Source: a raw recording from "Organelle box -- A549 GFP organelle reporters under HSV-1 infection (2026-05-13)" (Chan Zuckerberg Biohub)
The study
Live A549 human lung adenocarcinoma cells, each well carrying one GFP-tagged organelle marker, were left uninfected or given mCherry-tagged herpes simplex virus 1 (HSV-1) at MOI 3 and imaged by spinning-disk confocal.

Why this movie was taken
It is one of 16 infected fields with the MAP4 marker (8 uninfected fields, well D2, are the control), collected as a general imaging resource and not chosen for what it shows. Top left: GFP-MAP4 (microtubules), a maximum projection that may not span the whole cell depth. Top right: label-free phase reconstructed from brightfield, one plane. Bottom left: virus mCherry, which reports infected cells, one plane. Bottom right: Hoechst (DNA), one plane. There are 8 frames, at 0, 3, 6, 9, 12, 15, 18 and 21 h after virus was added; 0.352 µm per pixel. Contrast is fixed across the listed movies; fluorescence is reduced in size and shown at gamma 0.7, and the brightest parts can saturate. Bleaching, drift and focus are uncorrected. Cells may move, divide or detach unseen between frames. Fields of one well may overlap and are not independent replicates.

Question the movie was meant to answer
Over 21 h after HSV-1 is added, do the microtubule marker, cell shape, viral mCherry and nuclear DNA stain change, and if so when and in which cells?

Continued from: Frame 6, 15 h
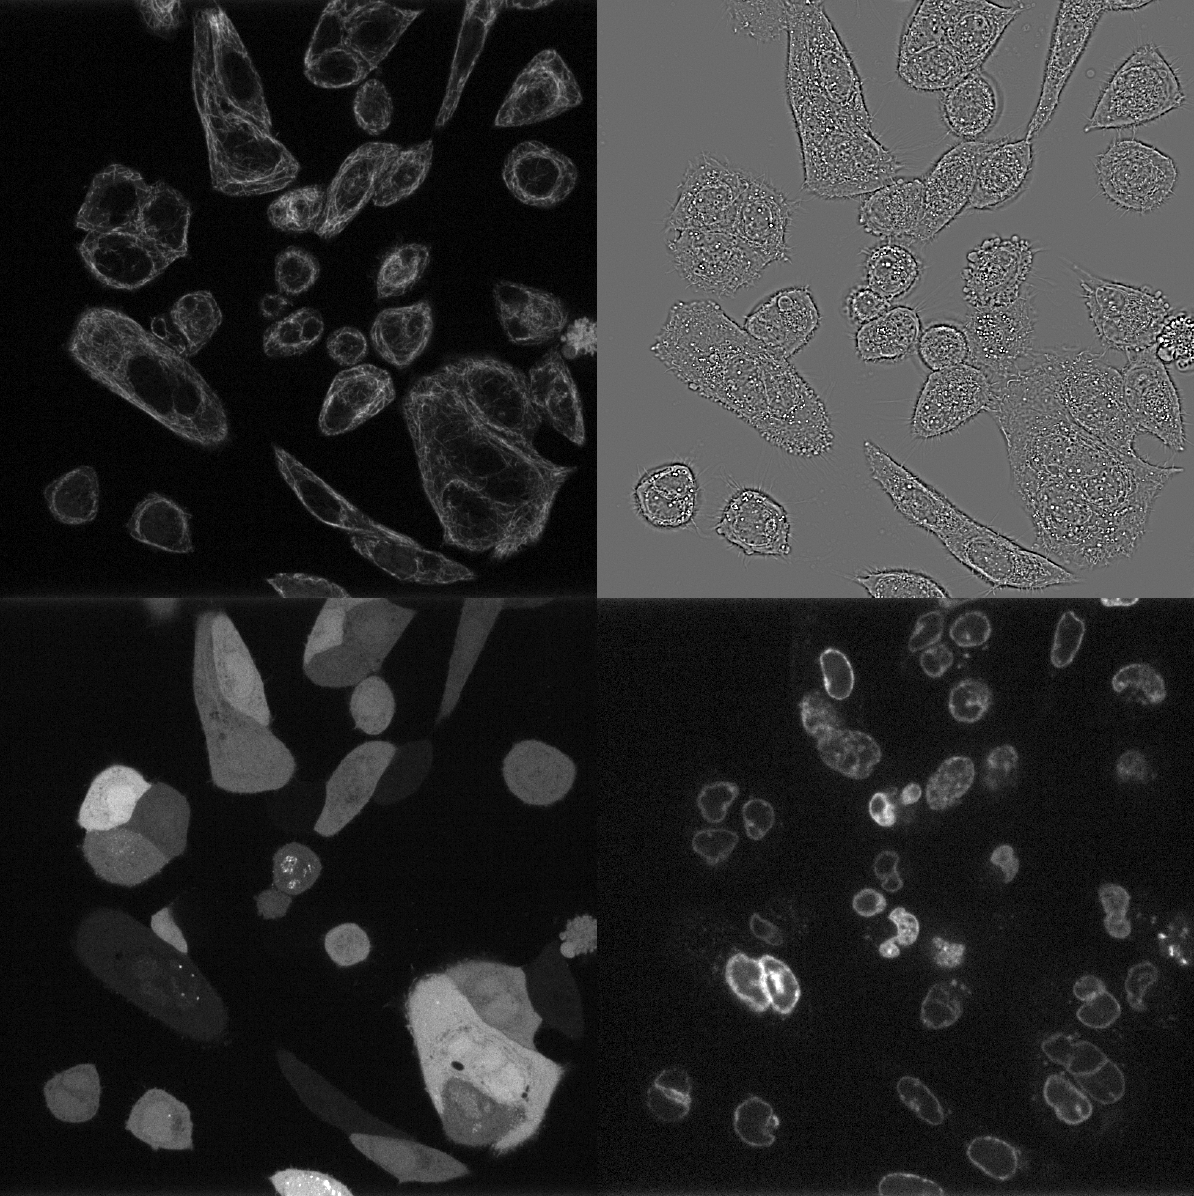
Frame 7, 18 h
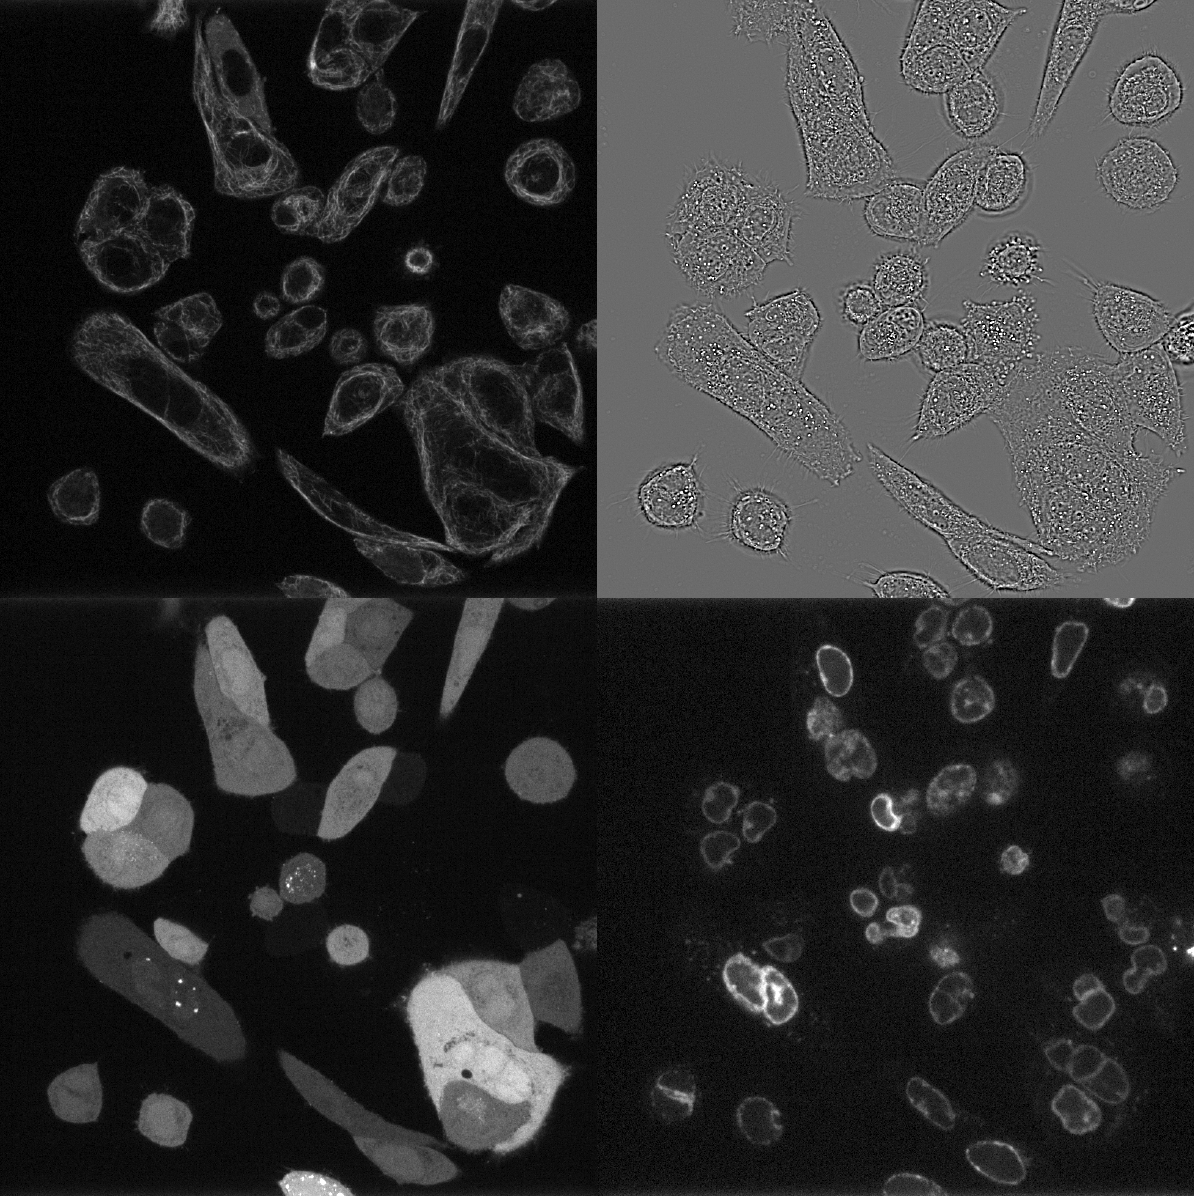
The infection is splitting into two phases: late cells are still raising viral protein steeply, while several early cells have slowed or levelled off. mCherry climbs in the binucleate cell, the two weaker trio cells, the thin upper cell, the lower spindle cell and the cell bordering the large one. It changes little in the brightest trio cell and the lower-left pair, and rises only about 15% in the round cell, perhaps because synthesis and loss now nearly balance. The large cell is an exception, an early starter still gaining about 30%. A second compact central cell is now faintly positive, supporting delayed or weak infection there.

Bright puncta strengthen in the binucleate cell and spread near the nucleus of the lower trio cell; assembly sites or aggregates remain possible.

In the brighter upper-left cell, the dense MAP4 filaments present at 15 h have given way to an almost even cytoplasmic haze that still spares the nucleus, while its dimmer neighbour keeps a full network. Either MAP4 has left the microtubules or they have come apart; HSV-1 ICP0 dismantles microtubules in other cells (PMC2882321). The ball below the top cluster also looks hazier.

An mCherry-dark central cell has collapsed into a small, spiky ball with condensed DNA, probably dying, and another at the upper right has rounded. Damage therefore does not require visible reporter.

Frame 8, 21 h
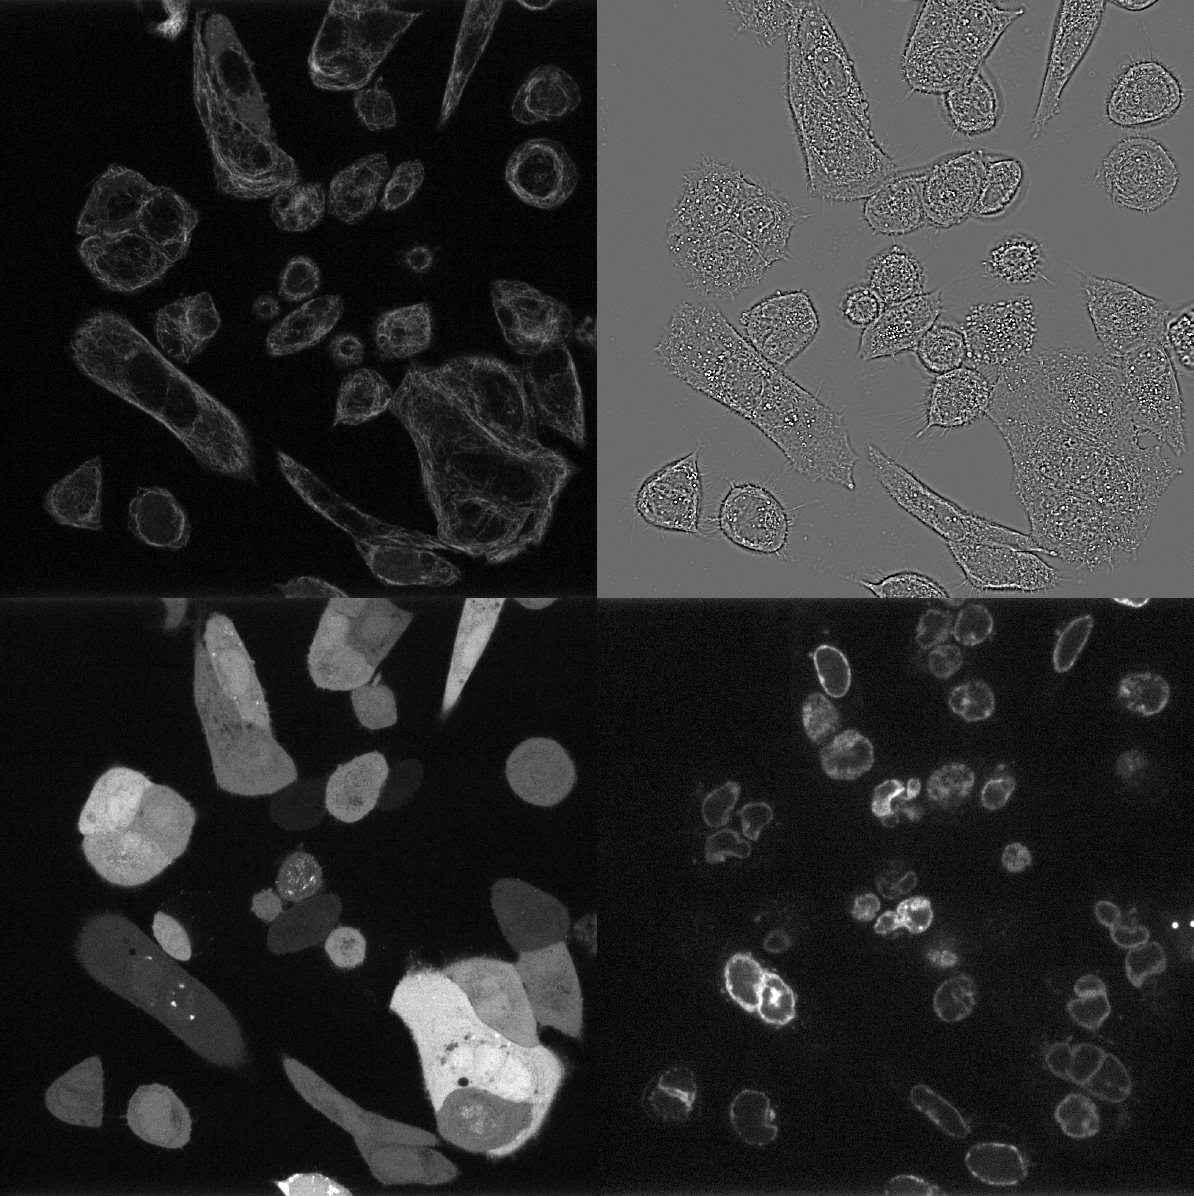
The late infections are still climbing while most early ones stay near plateau, so the cells are converging on infection without reaching one level of viral protein. mCherry rises sharply in the cell above the large one, its lower neighbour, the compact central cell and the thin upper cell; the two weaker trio cells also brighten, and the early-starting large cell still gains about 15%. The binucleate cell barely changes, so its low signal no longer looks like delay alone; genome dose or host restriction may limit its output.

Puncta become more prominent in the central round cell and appear in the upper-left elongated cell and the large cell, fitting late viral assembly or aggregation. That upper-left cell keeps its MAP4 haze, still excluded from the nucleus, so the loss of filaments there was not a passing change.

Shape remains a poor guide to stage: one mCherry-dark central cell contracts into a spiky, rounded form, while the newly positive central cell elongates and the lower-left pair partly respreads. MAP4 filaments persist in most cells, and hollow or rimmed nuclei remain common. The collapsed dark ball loses about 70% of its MAP4 signal, supporting death, but its cause stays open.

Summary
HSV-1 probably travels along microtubules to the nucleus, as known from other work, then makes the nucleus its factory. At 0–3 h the A549 cells were mostly spread, with MAP4 filaments reaching the cell edges; at 3 h only the isolated round cell was just above mCherry background. By 6 h many had contracted, drawing their filaments inward, while a few made faint mCherry. Several of those already had hollow Hoechst nuclei, consistent with replication compartments pushing host chromatin outward. Expression climbed strongly from 9 h and reached most cells by 12 h. The binucleate cell became faintly positive at 15 h, and other late cells were still brightening at 21 h while several early ones had levelled off. Touching cells kept different levels, so each largely ran on its own schedule. The large cell, possibly formed by fusion between 6 and 9 h, kept brightening, with extra signal over its three nuclei from 12 h. Most MAP4 networks were reshaped around nuclei, but one brighter upper-left cell lost its filaments to haze at 18 h. A few cells died or collapsed, but many survived to 21 h.

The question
Yes, all four change. Viral mCherry is absent at 0 h, barely detectable in one cell at 3 h, faint in a few at 6 h, widespread by 12 h and still rising in late cells at 21 h. DNA staining shifts to rims or hollow rings in many cells from 6 h, broadly tracking mCherry, although the binucleate cell's chromatin changed at 12 h, before its reporter was detectable. Cell shape and MAP4 change by 6 h, in dark cells too, and some contraction reversed. Three uninfected D2 fields behave differently: their cells spread to cover 88–97% of the field and mostly keep solid nuclei, whereas coverage here falls from 62% at 3 h to 39%, and falls in two other infected fields. MAP4 signal per covered area drops 43–48% in the three infected fields but changes by only -10 to +2% in the controls, so bleaching alone does not explain it. Controls keep dividing, while no mitosis is visible here after the cytokinesis seen at 0 h. These differences fit infection, but they compare one well with another, and fields may overlap. Bright nuclei dim in both wells, so some Hoechst fading may be bleaching. Three-hour sampling leaves onset times approximate.

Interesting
1. Viral puncta are not proportional to total mCherry. The binucleate cell stays dim yet carries bright spots at 15–21 h, and the central round cell is rich in spots, while the brighter large cell has few distinct ones; a bright cell at the lower edge has both. Assembly sites, aggregates or lysosomes are possible. I am confident of the pattern, not the cause; capsid, glycoprotein and LAMP1 staining would separate them.

2. MAP4 turns from dense filaments at 15 h to an even haze at 18–21 h in the brighter upper-left cell, while its nucleus stays dark and its neighbour keeps filaments. MAP4 may leave microtubules, perhaps after phosphorylation, or the microtubules may be dismantled, as HSV-1 ICP0 does in Vero cells (PMC2882321). The change is clear, its cause is not. Because the brighter large cell lacks this haze, mCherry bleed-through is unlikely. Tubulin co-imaging, z-stacks and FRAP would test it.

3. Several mCherry-dark cells round up or collapse, as in the spiky central ball. Abortive infection, bystander signalling or unrelated stress could explain this. Lobed nuclei are weaker evidence, because uninfected D2 cells have them too. The damage is clear, its cause uncertain; ICP4 staining, viral-genome FISH and death markers, scored against D2, would help.

